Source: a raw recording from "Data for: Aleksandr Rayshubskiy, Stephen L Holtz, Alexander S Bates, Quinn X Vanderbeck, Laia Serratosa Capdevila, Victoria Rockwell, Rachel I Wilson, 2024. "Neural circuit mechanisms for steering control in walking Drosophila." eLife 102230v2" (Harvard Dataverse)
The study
It concerns steering control in walking Drosophila. This part of the deposit holds 177 two-photon trials of the central complex, from four experimental and four control flies. File names suggest GCaMP6f in E-PG compass neurons, with puffs (presumably ATP) meant to activate P-EN1 neurons through the ATP-gated channel P2X2.

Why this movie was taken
It is one control trial, inferred to carry P2X2 without the P-EN1 driver, for comparison with experimental flies. It was not chosen for its content. The fly is living, inferred to be tethered on a ball; walking is not shown. Top: green is inferred GCaMP6f, magenta a red detector of unknown source. Bottom: green dF/F of the same field, black-red-yellow-white for 0 to 2.3, relative to each pixel's 20th percentile. There are 250 frames, 0.242 s apart, over 60.5 s. Inferred puffs: 4.0, 16.6, 22.3, 29.2, 36.0, 43.0, 49.7 and 56.2 s; substance, dose and site are unrecorded. Each frame averages 3 volumes of 16 planes, so depths overlap. It is smoothed, without motion correction, so brain movement can also change dF/F. The neuropil is unnamed; orientation and scale are unknown.

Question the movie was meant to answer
Where and when does the green signal change in this control fly, and do any changes bear a consistent relation to the inferred puff times?

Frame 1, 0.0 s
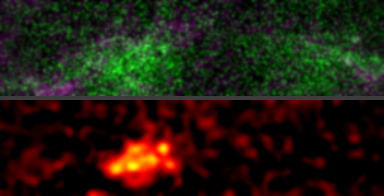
The cells filmed here are probably E-PG compass neurons carrying GCaMP6f, whose brightness reports calcium and so, roughly, firing. In other work, each E-PG neuron links one wedge of the ring-shaped ellipsoid body to one glomerulus of the protocerebral bridge. Local excitation and broad inhibition hold activity in a single bump around the ring, which represents heading and appears as a copy in each half of the bridge. P-EN1 neurons push the bump round as the fly turns. ATP puffs would drive P-EN1 cells bearing P2X2, but this control presumably lacks the driver, so any puff-locked change would point to pressure, brain movement, endogenous ATP receptors or leaky P2X2 expression.

Before the first inferred puff at 4.0 s, the compass network already holds a localized state: one compact group of neurites is well above its own low-activity level, with dF/F about 1 to 2, while the rest of the neuropil stays near baseline. The second broad green region has resting fluorescence but no matching rise, so a bridge-like pair of bumps is not evident, and which neuropil this is remains open. The patch probably is a heading bump, formed without stimulation; a single frame cannot exclude brain movement.

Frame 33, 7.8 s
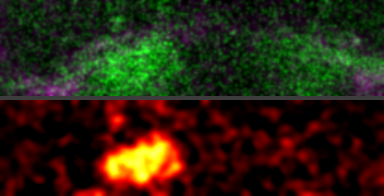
The compass network held its activity in the same group of neurites throughout, so the first inferred puff at 4.0 s did not visibly move the bump. Its mean dF/F was usually about 1.2 to 1.4, but it more than halved at 4.8 s, 0.8 s after the puff, and was back by 5.1 s. Two equally deep, one-frame dips came before the puff, at 1.7 and 2.2 s, so this one cannot be assigned to it. A slower sag to about 0.7 by 6.8 s also recovered, without spreading to the other green region.

A stable position with varying strength is what recurrent excitation with broad inhibition would give if the encoded heading barely changed. In other work, E-PG bump intensity rises with turning speed [PMC5440168], a possible cause here, but walking is not shown. The second region and the red-detector landmarks stayed steady through the brief dips, so a shift of the whole tissue is an unlikely cause. So fast a fall would need firing almost to stop, and movement confined to the bump remains possible.

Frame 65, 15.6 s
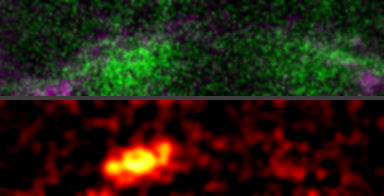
The E-PG network kept its bump in the same neurites through a stretch with no inferred puff, while its strength swung as widely as before. Two surges, at 8.0 and 11.4 s, were equally strong and carried part of the bump past the 2.3 display limit. Between them mean dF/F fell to about 1.0 at 9.5 s, and after the second it eased to about 0.9 by 14.1 s. These surges came 4.0 and 7.4 s after the last puff, which weakens any case that strength changes are puff-driven. Falls spread over a second or more are slow enough for GCaMP6f to follow.

Fixed position with changing gain again suggests a stable heading signal whose excitatory drive varies, perhaps with walking or arousal. By 15.6 s the active group has narrowed, with mean dF/F near 1.1. The red-detector landmarks moved by no more than about 1% of the field height, so tissue movement is a minor factor. The second region shows only a faint rise, near the flicker level. This is the baseline for the 16.6 s puff.

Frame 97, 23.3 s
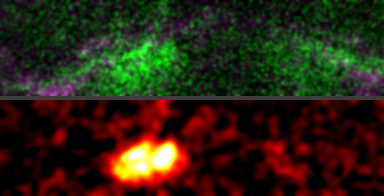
The E-PG network kept its bump in the same neighbourhood through two inferred puffs, while its strength rose and sagged twice. The narrow bump of 15.6 s had already broadened past the 2.3 display limit by 15.8 to 16.0 s, so this surge began before the 16.6 s puff. Activity stayed high until about 18.5 s, sagged to a mean near 1.0 at 19.0 and 19.9 s, then rebuilt to another strong peak at 21.9 s, 0.4 s before the 22.3 s puff. It was weakening again by 23.1 s. At 23.3 s the neurites nearest the second green region became strongest, at or above the display limit.

This may be a small bump shift, but similar excursions occurred earlier without a puff, and one sample cannot establish it. Both surges preceded their puffs, so the puffs did not start them. A small active patch at the field edge, present in most frames since about 3 s, faded during the 19 to 20 s sag, returned and faded again by 23.1 s, so it is probably part of the same active E-PG group. The second region showed no clear rise.

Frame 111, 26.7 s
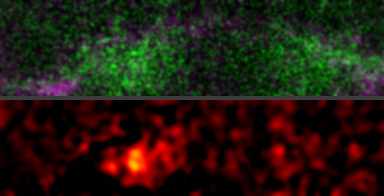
The E-PG bump surged, partly relaxed, rebuilt and then abruptly weakened, all in the same neighbourhood. About a third of it exceeded the 2.3 display limit at 23.8 s, about 1.5 s after the puff. Its mean fell to about 1.1 by 24.8 s, then recovered to about 1.6 by 26.0 s without another puff. Between 26.5 and 26.7 s, within one frame interval, it dropped from 1.5 to about 0.6, leaving only a small core near 1. The neurites nearest the second region did not stay dominant, so the shift suggested at 23.3 s now looks more like transient redistribution.

The 23.8 s surge matched one at 21.9 s, before the puff, and this rebound needed no puff either, so neither can be assigned to it. The final drop, 4.4 s after the puff, resembles the one-frame dips of the first five seconds and probably reflects a brief loss of excitatory drive. The edge patch disappeared with it. The second region kept its resting signal and the red-detector landmarks moved by less than 1% of the field height, so whole-tissue movement is unlikely, though a slight depth change is possible.

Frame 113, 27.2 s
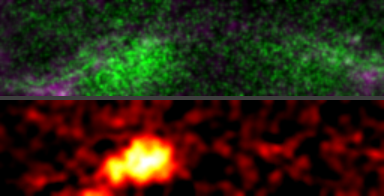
The E-PG network restored its bump almost as fast as it had lost it. In the same neurites, mean dF/F climbed from about 0.6 at 26.7 s to 0.85 at 27.0 s, in several separate cores, then to about 1.5 at 27.2 s as a merged patch touching the 2.3 display limit. This rebound came 4.9 s after the last inferred puff and 2 s before the next, so it shows again that large rises do not need a puff.

Recurrent excitation could rebuild the bump in place if drive returned, and GCaMP6f can rise this quickly. The edge patch reappeared with the bump, as expected if both belong to one active group. The red-detector landmarks stayed in place through the dip and the recovery, and the nearest one did not return to its earlier brightness when the bump did. Tissue movement therefore explains the episode less well than a pause in firing, although movement confined to the bump cannot be excluded. The second region neither dimmed clearly at the dip nor rose now.

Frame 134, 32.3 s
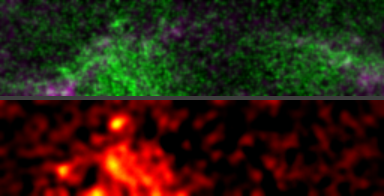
The E-PG bump dipped, rebuilt and then began to leave its place, with no clear change linked to the 29.2 s puff. Its mean fell to about 0.8 at 28.2 s, but by 28.9 s, before the puff, part of it was above the 2.3 display limit. It was slightly weaker at 29.6 s and equally strong at 30.1 and 30.6 s. This puff therefore did not start the surge, and saturation could hide any small addition.

From about 31 s a small spot outside the bump, which had flickered weakly in the same place since early in the trial, brightened steadily to a peak at 32.1 s. The main core was still near 1.4 then, and its centre moved away from the second region. By 32.3 s it had halved, leaving a diffuse active zone reaching the field edge. The red-detector landmarks had slipped by about 2% of the field height near 30 s but were steady from 31.3 to 32.3 s. This therefore looks like activity passing to neighbouring E-PG neurites, probably the start of a heading shift, rather than tissue movement. The second region still gained no bump.

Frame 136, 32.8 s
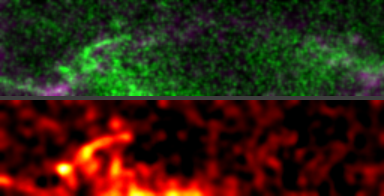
The E-PG bump is moving out of the first region and recruiting a different set of neurites. By 32.6 s the broad core had dropped to about 0.4 while a band at the field edge, between the two regions, rose abruptly to mean dF/F near 0.8. At the same time a thin, curved process along the first region's border and a second fine process beside the nearby red-detector landmark switched on. By 32.8 s the curved process is sharply outlined with dF/F near 1.7, narrow strands remain inside the former bump, and the lone spot of 32.3 s has faded.

The landmarks stayed within about 1% of the field height, so new anatomy did not slide into view; the curved process was already faintly present at rest. It is probably a bundle of E-PG neurites filling with calcium as their cells join the bump. In a fly of the same data set with P2X2 in its P-EN1 neurons, a fine process beside the neuropil likewise brightens when the bump reaches nearby neurites. The change comes over 3 s after the 29.2 s puff and before the next, so it is not puff-locked. The second region still gains no bump.

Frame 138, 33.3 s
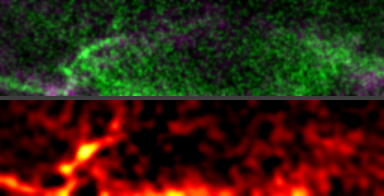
The E-PG bump is travelling along the field edge, and the second region shows its first appreciable rise. The strands inside the former bump have dimmed to near baseline, and the band at the field edge has spread toward the second region. By 33.3 s the near part of that region is diffusely raised, with a core near 1.7 at the edge and a brighter GCaMP signal.

The thin, curved process persists through 33.3 s, with its brightest stretch near 2, and it now continues into the process beside the red-detector landmark, which is still brightening. The landmarks remain in place, so this continuity suggests one E-PG neurite bundle carrying calcium from newly active cells; an autofluorescent sheath should not switch on with the bump. A heading change would move activity along the E-PG array in this way, although most of the path lies at or beyond the field edge. The rise comes 4.1 s after the last puff and before the next, so it is not clearly puff-locked.

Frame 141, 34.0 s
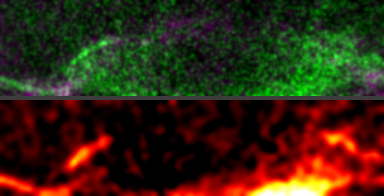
The E-PG bump has moved along the array into the second region, which has its first strong, localized activity. The band at the field edge dimmed on the side near the former bump as it strengthened in the second region. Most of the gain came between 33.8 and 34.0 s, when a compact core there rose past the 2.3 display limit and its GCaMP signal brightened. A heading change would move activity this way, as excitation recruits neighbouring neurons and inhibition silences the old site. The whole passage from the first region took about 2 s.

The red-detector landmarks stayed in place throughout, which favours calcium over a lurch. The first region's curved process is now dimming, while a similar arc along the second region's border has brightened together with the core. Each arc therefore follows the bump on its own side, as E-PG neurites serving neighbouring parts of the array would. The core, 4.8 s after the last puff and 2 s before the next, has no clear puff relation.

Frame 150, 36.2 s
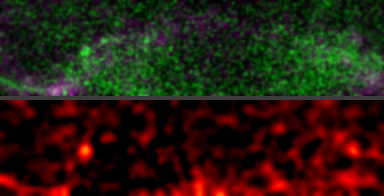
The E-PG bump did not settle in the second region: it faded there over about 2 s, leaving only weaker activity at the field edge between the regions by 36.2 s. The edge core was still saturated at 34.5 s, then shrank to about 1.7 to 2 by 35.5 s and was gone from that region by 36.2 s. As it went, the centre of the remaining activity, near 1, moved back along the edge toward the middle. This is slower than GCaMP6f decay alone, so the bump probably slid back and mostly beyond the field edge, though weaker firing could contribute. The former site did not regain it.

The arc along the second region's border peaked near 2 at 34.7 s and faded with the core, while the first region's curved process had sunk to a faint remnant by 34.9 s. The red-detector landmarks moved by less than 1% of the field height, so these fades are probably neural. The decline began well before the 36.0 s puff, which therefore did not cause it, and 0.2 s later no response is evident; a lone spot is too brief to count.

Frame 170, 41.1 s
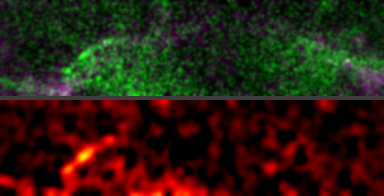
The E-PG network kept its main visible activity at the field edge between the two green regions for about 4 s, and the 36.0 s puff evoked no clear response. That edge activity fluctuated around 1 to 1.5 and never disappeared, while both regions stayed near baseline inside. This fits a bump lying mostly beyond the imaged field.

From about 40.6 s, 4.4 s after the puff, the visible activity moved along the edge toward the first region, whose interior rose weakly. By 41.1 s the thin arc along that region's border had brightened to nearly 2. Its outline was faintly visible throughout, and the 36.2 s spot lies on it, so that spot was probably part of this structure. The arc, the interior and the edge activity changed together while the red-detector landmarks shifted by less than 1% of the field height, which favours a partial return of the bump toward its first site, with calcium entering the neurites that serve it. The process at the field edge dimmed instead, so it probably carries other E-PG neurites.

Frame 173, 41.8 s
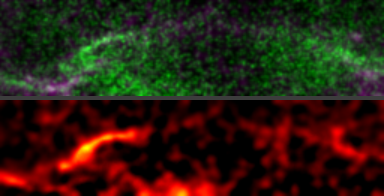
The E-PG bump lingers beside the first region while the tissue makes a small slip. The interior of that region stays weakly raised, and the field-edge activity persists, dipping to about 1 at 41.5 s and reaching about 1.7 at 41.8 s, partly inside the region. The border arc weakened to about 1.3 by 41.5 s, then at 41.8 s became a longer, continuous line with a core near 1.8, and a fainter line, below 1, appeared along the other region's border.

The red-detector landmarks moved by about 1.5% of the field height over these frames. Allowing for that, the arc was no stronger at 41.8 s than at 41.1 s, so its lengthening and the line on the opposite border probably owe something to displacement. The arc itself is better read as a bundle of E-PG neurites that stays active while the bump is near. The edge process, dim at 41.5 s, partly recovered. All of this precedes the 43.0 s puff, so that puff will start from an unsettled baseline.

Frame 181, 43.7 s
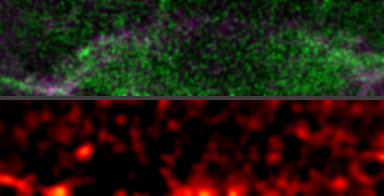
The E-PG bump drifts back along the field edge, and 0.7 s after the 43.0 s puff the network shows no clear response. The weak activity inside the first, arc-bordered region was gone by 42.3 s, and the edge activity, fluctuating at roughly 1 to 1.5, came to lie between the two green regions. Most of this occurred by 42.5 s, before the puff, and it is probably a slight bump shift.

The border arc lost much of its length by 42.0 s, weakened to about 1 by 42.5 s, blurred at 43.0 s and was only a spot by 43.7 s. It thus dimmed as activity moved away from its side, as E-PG neurites serving that part of the array would. The edge process held at a moderate level, and the core near 1.6 beside the red-detector landmark at 43.7 s lies on it. Small slips, about 1% of the field height, accompanied the arc's brief blurring and recovery, so puff pressure or other movement could have affected single frames, but the fading began earlier.

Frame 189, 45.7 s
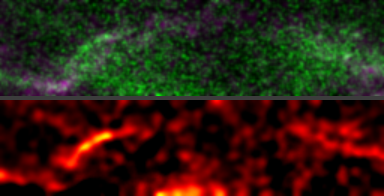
The E-PG bump probably still sits at the field edge between the two green regions, with no clear response to the 43.0 s puff, while the brain itself begins to lurch. The edge activity persisted, with cores of roughly 1.2 to 1.9, but neither advanced steadily nor spread far into either region. The edge process stayed bright to 44.9 s and then dropped to about a third of that by 45.2 s.

Between 45.2 and 45.7 s the red-detector landmarks and both regions shifted together by about 4% of the field height, far more than at any earlier time. As they did, the border arc lengthened to a continuous line near 1.9 and a fainter line reappeared along the other region's border. Allowing for the shift, the arc rose only modestly and the opposite line did not change, so displacement explains much of both. The process dropped as the lurch was beginning, so a change in firing is possible there. The movement began about 2 s after the puff, and none followed earlier puffs, which argues against puff pressure as its cause.

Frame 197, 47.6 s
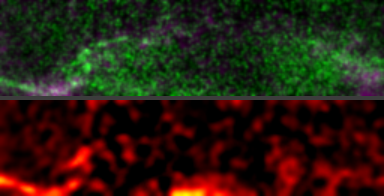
The E-PG bump probably remains at the field edge between the two green regions, while the displaced tissue reaches its furthest point and returns. The landmarks shifted by about 6% of the field height at 45.9 s and slid back to their usual place by about 47.4 s. The edge activity dipped and recovered several times and reached nearly 2 by 47.6 s, without travelling into either region, as if heading changed little.

The border arc peaked above 2 at 45.9 s and was only a short piece near 1 by 47.4 s, and the line along the other region's border vanished by then too. Allowing for the shift, the arc varied little and the opposite line did not rise, so these outlines mainly mark fluorescent neurites carried across their resting positions and back. The edge process did regain strength, reaching the red-detector landmark, so its neurites probably became active again, though the shift complicates this. No inferred puff fell in this interval, so such displacement needs no puff.

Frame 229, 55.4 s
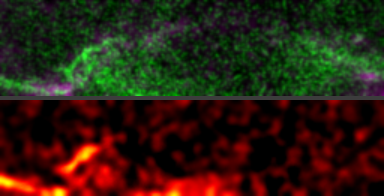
The E-PG bump probably stays near the field edge between the two green regions, and the 49.7 s puff evokes no clear increase. The edge activity flickers between about 0.7 and 1.6, in frames before and after the puff, without a lasting decline. From about 54.7 s it leans toward the first, arc-bordered region, whose interior rises faintly, which could be another small bump shift.

The border arc supports this. It was strong at about 49 s, held a moderate level through the puff, dipped briefly at 52.7 s and rose again from 54.7 s, together with the weak interior signal. The edge process dipped between about 51.5 and 52.7 s, recovered at once and climbed by 55.4 s. Joint increases in the arc, the process and the nearby edge activity fit E-PG neurites of one active group. The red-detector landmarks slipped by about 1.5% of the field height at 54.2 to 54.9 s and had largely returned by 55.4 s, so movement may add to the change without accounting for all of it. The recovery precedes the 56.2 s puff.

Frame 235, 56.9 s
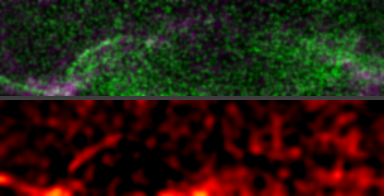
The E-PG bump probably still sits at the field edge between the two green regions, and the final puff at 56.2 s evokes no clear increase by 0.7 s. The edge activity fluctuates at about 1 to 1.7, and its lean toward the arc-bordered region at 55.4 s is undone, with that region's interior back at baseline. By 56.9 s the opposite region is slightly raised, but diffusely and below 1, which could be weak drive.

The edge process peaked at 55.7 s and the border arc stayed strong to 55.9 s; both were falling by 56.1 s, before the puff, and had lost about half or more of their strength by 56.9 s. They dimmed as activity left their side, as expected of neurites serving that part of the array. The fall continued across the puff while the red-detector landmarks slipped back by about 1% of the field height, so a small puff-driven contribution is possible, but it started too early to be the cause. Across the eight puffs, changes in the bump, edge activity and processes were no larger or more consistent than at random times.

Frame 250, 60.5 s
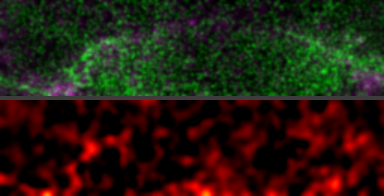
The E-PG bump probably remains mostly beyond the field edge between the two green regions as the trial ends, with no sustained response in the 4.3 s after the last puff. The edge activity gathers into compact cores near 1.7 at times between 58.1 and 59.0 s, weakens to about 1 by about 60 s and partly recovers by 60.5 s, without entering either region. The faint rise in the region opposite the arc stays patchy and below 1, so it was probably flicker.

The border arc persists at low strength, often as short pieces, while the edge process fades, returns by 59.3 s and is mostly lost by 60.5 s. Different E-PG neurites may be weakening at different times; the tissue also drifted sideways by a few percent of the field height, which could clip the process where it leaves the field.

Over the trial, the strongest bump fluctuations and its move between regions followed no consistent puff timing. An experimental fly of the same data set moved its bump within about 1 s of every puff. The contrast fits spontaneous compass dynamics without P-EN1 drive, but unrecorded walking, display saturation and activity out of view mean one trial cannot exclude small puff effects.

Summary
The cells are probably E-PG compass neurons, in which, from other work, local excitation and broad inhibition hold one activity bump that represents heading. From 0 to about 32 s, the network kept a bump in one region while its mean strength swung between about 0.6 and 1.9, parts passing the 2.3 display limit, with one-frame dips such as that at 26.7 s. Between about 32 and 34 s the bump left this region, passed along the field edge and entered the second region, peaking beyond the display limit at 34.0 s. The landmarks in the red detector moved by less than about 1% of the field height then, so this is probably a heading shift. By 36.2 s activity had returned to the field edge between the regions, where it stayed, fluctuating, to 60.5 s, leaning briefly toward the first region near 41 and 55 s. The bump probably lay mostly out of view. Thin border processes switched on as the bump moved and are probably E-PG neurites. Real movement was mostly small, except a lurch of about 6% of the field height at 45.2–47.4 s.

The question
The movie answers partly. It shows well where and when green changes: in the first region until about 32 s (0.0, 27.2 s), in the second near 34.0 s, then at the field edge and along thin processes (41.1, 55.4 s). I saw no consistent relation to the inferred puffs. Surges began before the 16.6 and 29.2 s puffs, and an equal surge at 21.9 s preceded the 22.3 s puff. The dip at 4.8 s matched dips at 1.7 and 2.2 s, before any puff. The second-region peak came 4.8 s after one puff and 2 s before the next. The 36.0, 43.0, 49.7 and 56.2 s puffs evoked no clear increase, and changes averaged over all puffs were no larger than at random times. In one experimental fly from the same set, every puff moved the bump within about 1 s. Saturation, a bump largely out of view and inferred timing leave small effects possible.

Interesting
1. The E-PG bump changed strength severalfold while staying in place (0–32 s), including falls by more than half within one frame interval (1.7, 2.2, 4.8, 26.7 s). Excitatory drive may vary; in other work bump intensity rises with turning speed [PMC5440168]. I am fairly sure of the fluctuation, less of its cause. Faster imaging with ball rotation recorded would test this.

2. The bump left one region and reached the second within about 2 s, through a band at the field edge (32.3–34.0 s), while landmarks stayed still. It probably travelled along the compass array rather than jumping. I am fairly sure of a real relocation, less of its path, part of which is out of view. A larger field covering the whole neuropil, with heading recorded, would settle it.

3. A curved process along the first region's border, faint at rest before 32 s, brightened as the bump left and again near 41 and 55 s, when edge activity lay closest to it. It is probably a bundle of E-PG neurites filled with calcium; a similar process follows the bump in an experimental fly. I am fairly sure that its brightness follows activity, but not of its identity. At 45.7 s its lengthening was partly displacement. Separate imaging planes and a calcium-insensitive E-PG label would test this.

